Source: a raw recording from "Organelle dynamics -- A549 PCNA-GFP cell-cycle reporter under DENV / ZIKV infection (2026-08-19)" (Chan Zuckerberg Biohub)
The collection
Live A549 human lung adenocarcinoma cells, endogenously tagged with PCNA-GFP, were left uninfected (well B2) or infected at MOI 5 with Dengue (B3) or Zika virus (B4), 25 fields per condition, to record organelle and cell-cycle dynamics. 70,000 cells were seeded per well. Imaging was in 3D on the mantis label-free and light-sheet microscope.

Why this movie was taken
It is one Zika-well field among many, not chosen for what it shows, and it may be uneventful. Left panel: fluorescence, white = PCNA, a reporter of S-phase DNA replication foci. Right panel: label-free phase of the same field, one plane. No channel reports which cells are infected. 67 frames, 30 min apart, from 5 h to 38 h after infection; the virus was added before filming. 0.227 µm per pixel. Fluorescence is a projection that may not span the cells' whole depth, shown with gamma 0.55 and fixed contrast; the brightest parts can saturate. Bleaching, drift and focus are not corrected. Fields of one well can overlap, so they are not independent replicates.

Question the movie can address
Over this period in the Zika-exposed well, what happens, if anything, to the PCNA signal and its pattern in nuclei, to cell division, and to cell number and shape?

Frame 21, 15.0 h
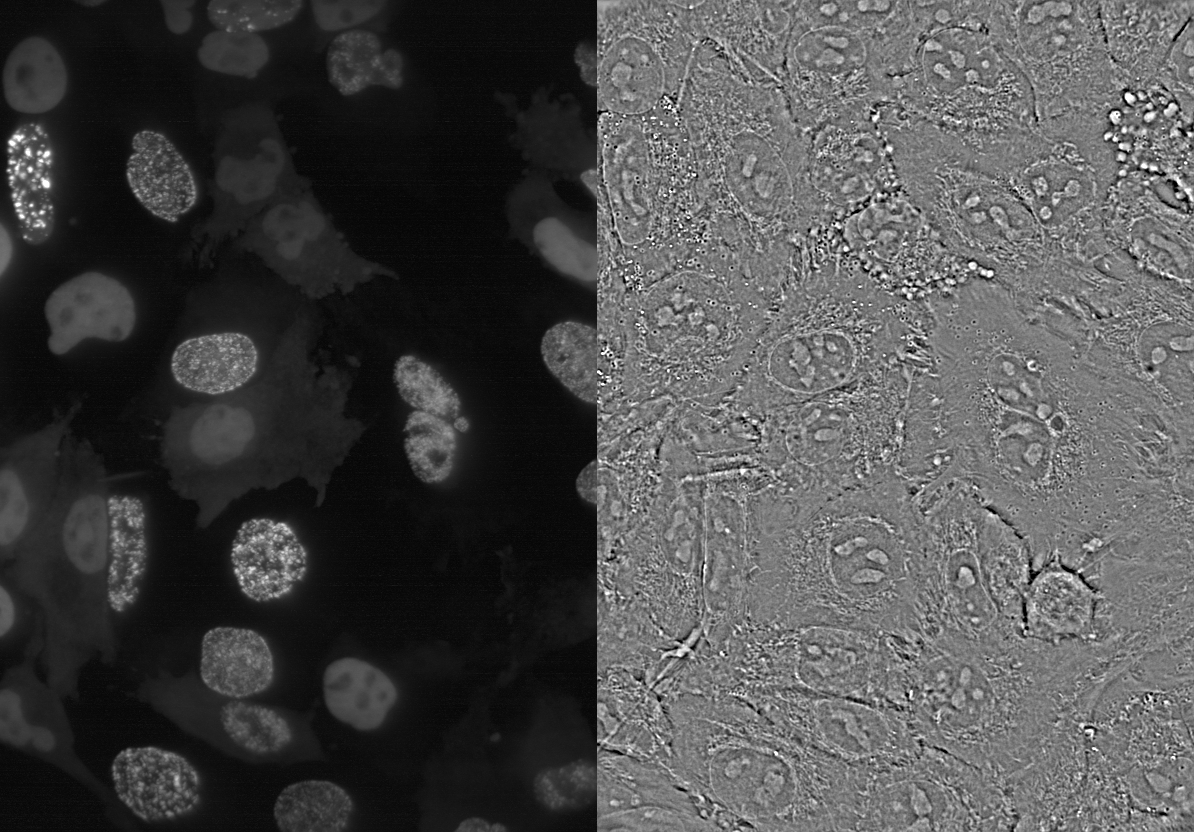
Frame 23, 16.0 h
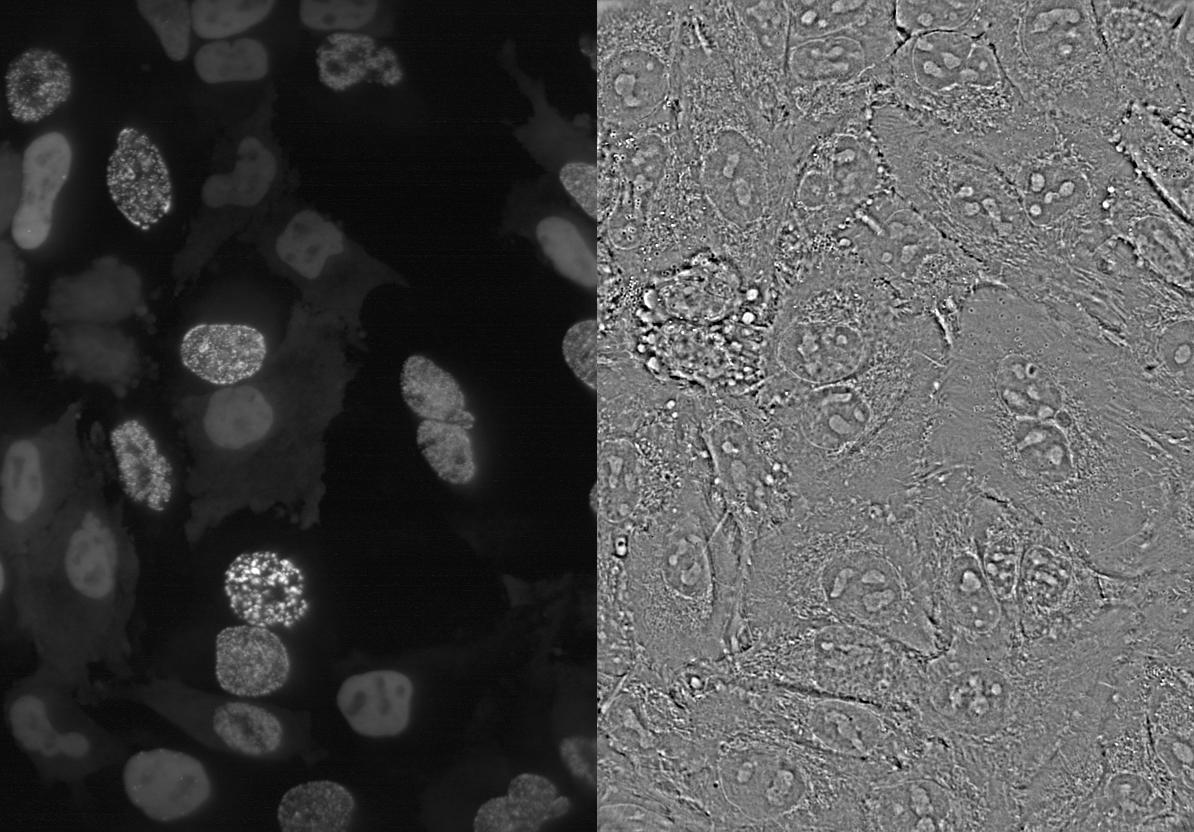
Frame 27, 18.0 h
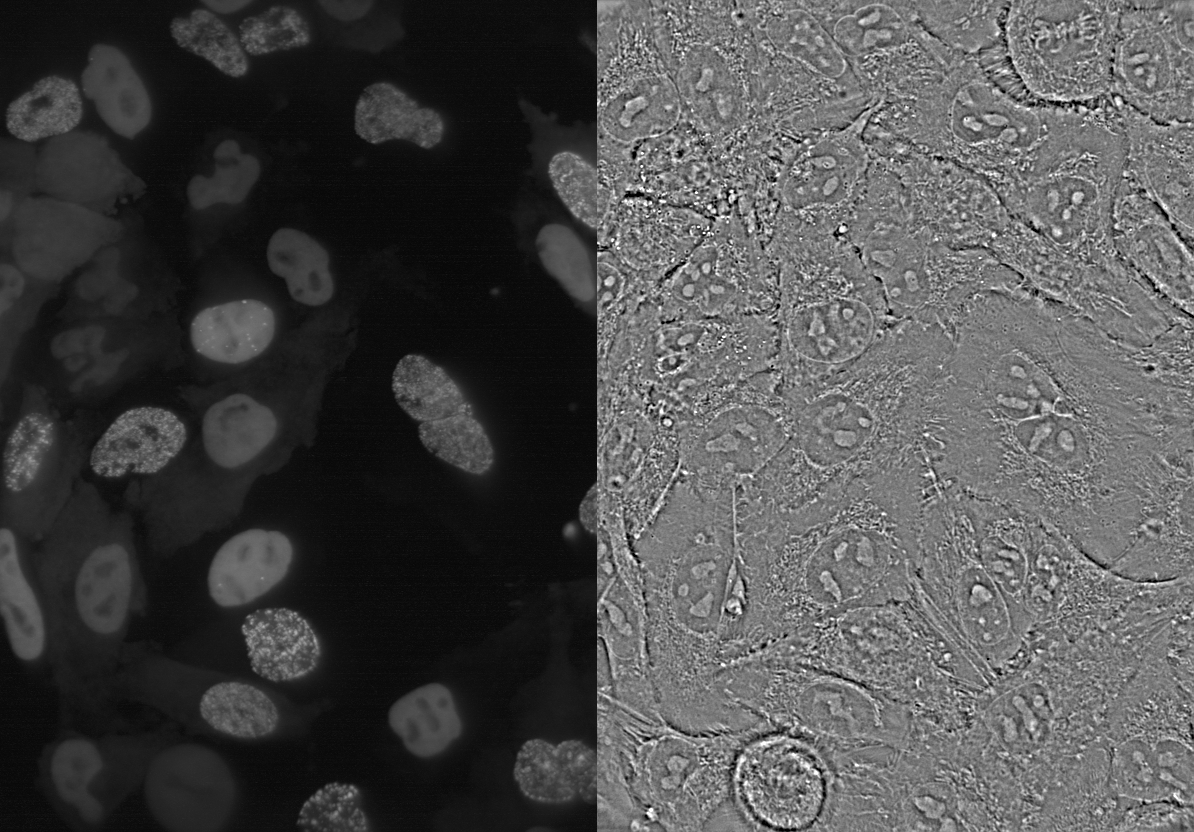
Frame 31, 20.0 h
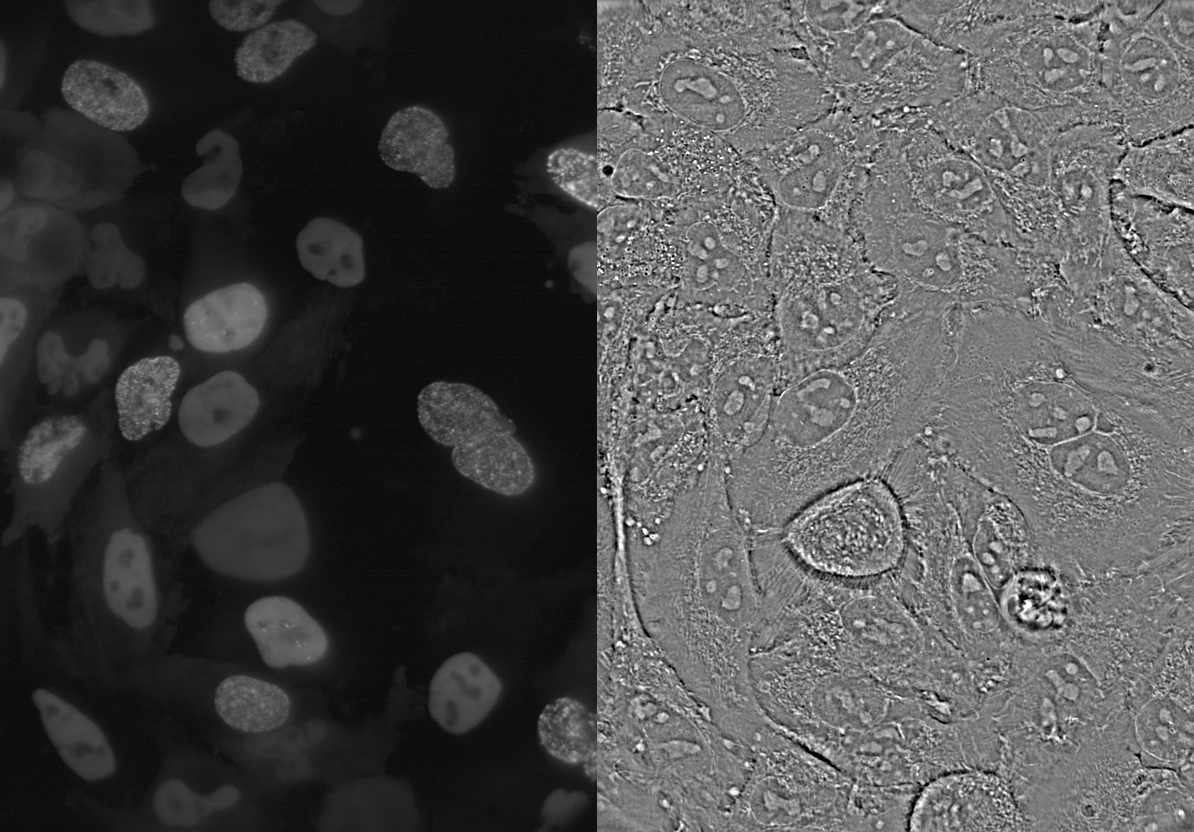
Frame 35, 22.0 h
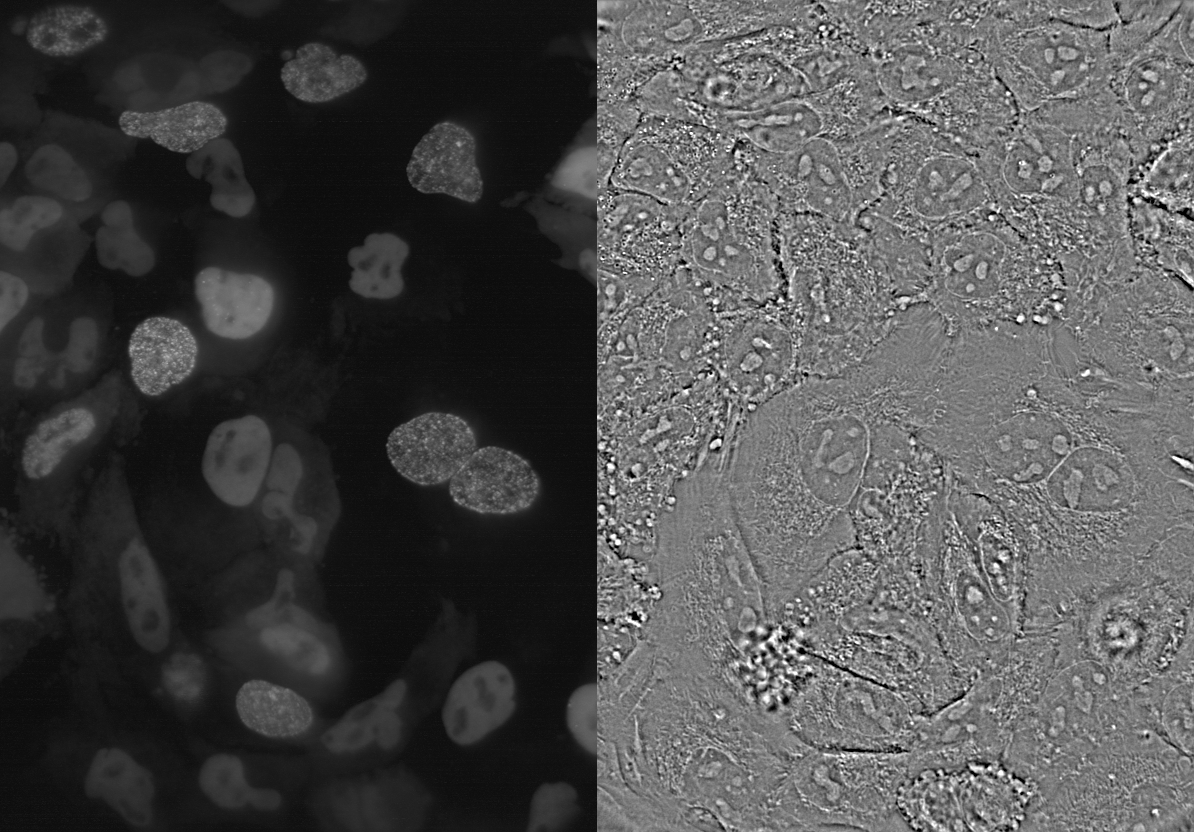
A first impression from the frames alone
One cell spends about 20 h in S phase, holds late-S clumps for hours, then dies without finishing. Seen: followed across the sheets, this nucleus gains foci at 14.5 h, has fine foci from about 20 to 28 h, coarse ones by 30-31 h, and bright clumps from about 33 to 35 h before the cell dies at 35.5 h. The notes describe its start and its death as separate events and never add up the S phase. In early cells the same bright-clump stage lasted about an hour: the indented nucleus had clumps at 11.5-12.0 h and was nearly smooth at 12.5 h, and the round nucleus cleared between 16.0 and 17.0 h. Inference: late-replicating DNA could not be completed, through slow forks, nucleotide shortage, checkpoint braking or early dying. It need not be viral, since the summary reports an uninfected nucleus with foci for about 25 h. The dwell in the clump stage is more telling than total S length.

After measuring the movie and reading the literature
A 21-hour DNA-copying phase ending in death
One cell in the Zika-treated well copied its DNA for about 21 hours and died before finishing; 3 of 17 fully followed uninfected cells took longer still, so the total length does not point to the virus, while its long final stage was rare and its cause was not tested.

What could not be tested comes first: no channel shows infection, DNA synthesis rate or damage, and deaths in S were not counted by condition, so the cause of this cell's slow S phase and death stays open.

The cell is real. One nucleus is smooth at 14.0 h, acquires foci at 14.5 h, coarsens after about 26-30 h, keeps bright foci until 35.0 h, and at 35.5 h the foci disperse and the cell blebs and fragments. It spent 20.5-21 h in visible S phase without dividing.

Total length is not special. Of 17 fully seen uninfected S phases, 3 were longer (21.5, 25.5, 29.5 h) and 2 more lasted 20.0 h. The 25.5 h cell cleared its foci and divided; the 29.5 h cell had a few foci left near the film's end.

The late stage is unusual. It stayed above focus CV 0.30 for 5.5 h; 1 of 63 comparison S phases matched that (1 of 27 uninfected, 0 of 30 Zika, 0 of 6 dengue). That uninfected nucleus held it for 7.5 h and cleared. The reader's 'about an hour' is nearer 2 h, and the focal cell never reached the contrast of typical final clumps (0.44 against 0.48-0.49). A second nucleus in the same field kept sparse foci for about 5 h and finished, missed by the CV measure.

Evidence against my ordinary reading: the cell outlasted all 16 fully seen completed Zika-well S phases; among entries at 12.5-19.5 h only 4 of 11 Zika-well tracks were seen to finish, against 8 of 15 uninfected, though lost tracks count as unfinished; and its integrated PCNA fell at 23-25 h when two tracked controls rose overall. Evidence against a viral reading: completed S phases were shorter in Zika fields (11.75 against 16.5 h), as was late dwell (2.0 against 2.5 h), but these sets exclude dying cells and rest on one well each.

Could processing produce it? Onset and death are visible in raw frames and in phase, with 30-min precision, so length is safe. Clump contrast is less safe: the nucleus folded and shrank to 0.62 of its area, and a projection that misses part of the depth can change both contrast and total signal. Gamma was inverted and nothing saturated.

The nearest paper opened, PMC3447815, already reports drug-prolonged S phase by PCNA; PMC6423720 reports single-cell variation. The record has no S-phase data. What is left is one described cell: a long S phase, a rare long late stage, and death, cause unknown.

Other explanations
1. Nuclear folding and shrinkage before death raise focus contrast and stretch the apparent clump stage (contributing, about 45%; can coexist with the main explanation). For: area 0.62, mean up 1.5-fold, indentation from about 26 h. Against: foci also visibly coarsen as in normal late S; 1 uninfected S phase completed with area ratio 0.63.
2. Virus- or stress-induced slow forks or checkpoint braking preventing completion (about 20%). For: points (a)-(d). Against: 3 of 17 uninfected S phases longer; completed S phases shorter in Zika (median 11.75 h, n=16) than uninfected (16.5 h, n=17; p about 1e-5 per nucleus) and late dwell shorter (2.0 against 2.5 h, p=0.04), though both exclude cells that died. No marker.
3. Imaging light or culture conditions lengthen S in all wells (about 35%, compatible with the main explanation). For: uninfected 14-29.5 h against 7.2 h in published HeLa. Against: different cell lines, no unilluminated control.
4. Two nuclei joined (<3%): a check shows one nucleus in every frame.
5. Projection or display artefact (<5% for S length): see full report.

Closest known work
Nearest, PMC3447815 (opened, passages): live endogenous PCNA in HeLa; S phase 7.2 h, late S the longest stage (244 min); low-dose hydroxyurea stretches S to 16-20 h while cells keep an early-like fine pattern. Same: PCNA sub-stages, prolonged S. Differs: no virus; this cell advances to coarse late foci.
PMC6423720 (opened, passages): PCNA-timed phases in RPE, U2OS, H9; S length varies between single cells and aphidicolin lengthens it. Differs: no virus, no A549.
PMC9093132 (opened, passages): Zika in human neural progenitors, DNA damage and unscheduled mitotic entry. Differs: mitosis, not slow S.
PMC5464964 (opened, no passage matched): endogenous PCNA reporter.
PMC7349056 (not opened, abstract opening): Zika-induced death in A549; bears on the death only.
PMC12738901, PMC10620154 (not opened): light stress and mitotic timing.
Left as new: only the description of one A549 cell dying in a long late S in a Zika-exposed well.

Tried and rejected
Automatic tracker for the focal cell jumped to a smooth neighbour at frame 22; discarded, replaced by hand waypoints with visibly poor outlines at frames 20, 21, 46, 48, 50, 53, 54, 56. First segmentation over-split nuclei, replaced. Dwell depends on threshold: focal 6.5, 5.5, 5.0, 0.5 h at CV 0.25, 0.30, 0.35, 0.40; uninfected maxima 12.5, 7.5, 5.0, 4.0 h; Zika maxima 5.0, 4.0, 3.0, 2.0 h. The focal cell thus exceeds every completed Zika-well cell except at the highest threshold. Comparison tracks are automated; few were checked by eye, and some leave at the field edge. Field-wide dimming at 23-25 h: of 13 tracked nuclei with stable area the focal one fell to 0.64, one fell further (0.35) and 11 ranged 0.80-1.94, so not a uniform illumination step. No repeated frames in four movies checked. A bottom-centre nucleus in the main field began foci at frame 20 and cleared at frame 55, about 17 h, with sparse coarse foci for about 5 h by eye but CV below 0.20: a second long late stage in the same field that the CV measure misses, so dwell counts are lower bounds in every well. Shorter completed S in Zika wells is not claimed as viral: one well each, differing density, overlapping fields possible, death removes slow cells.

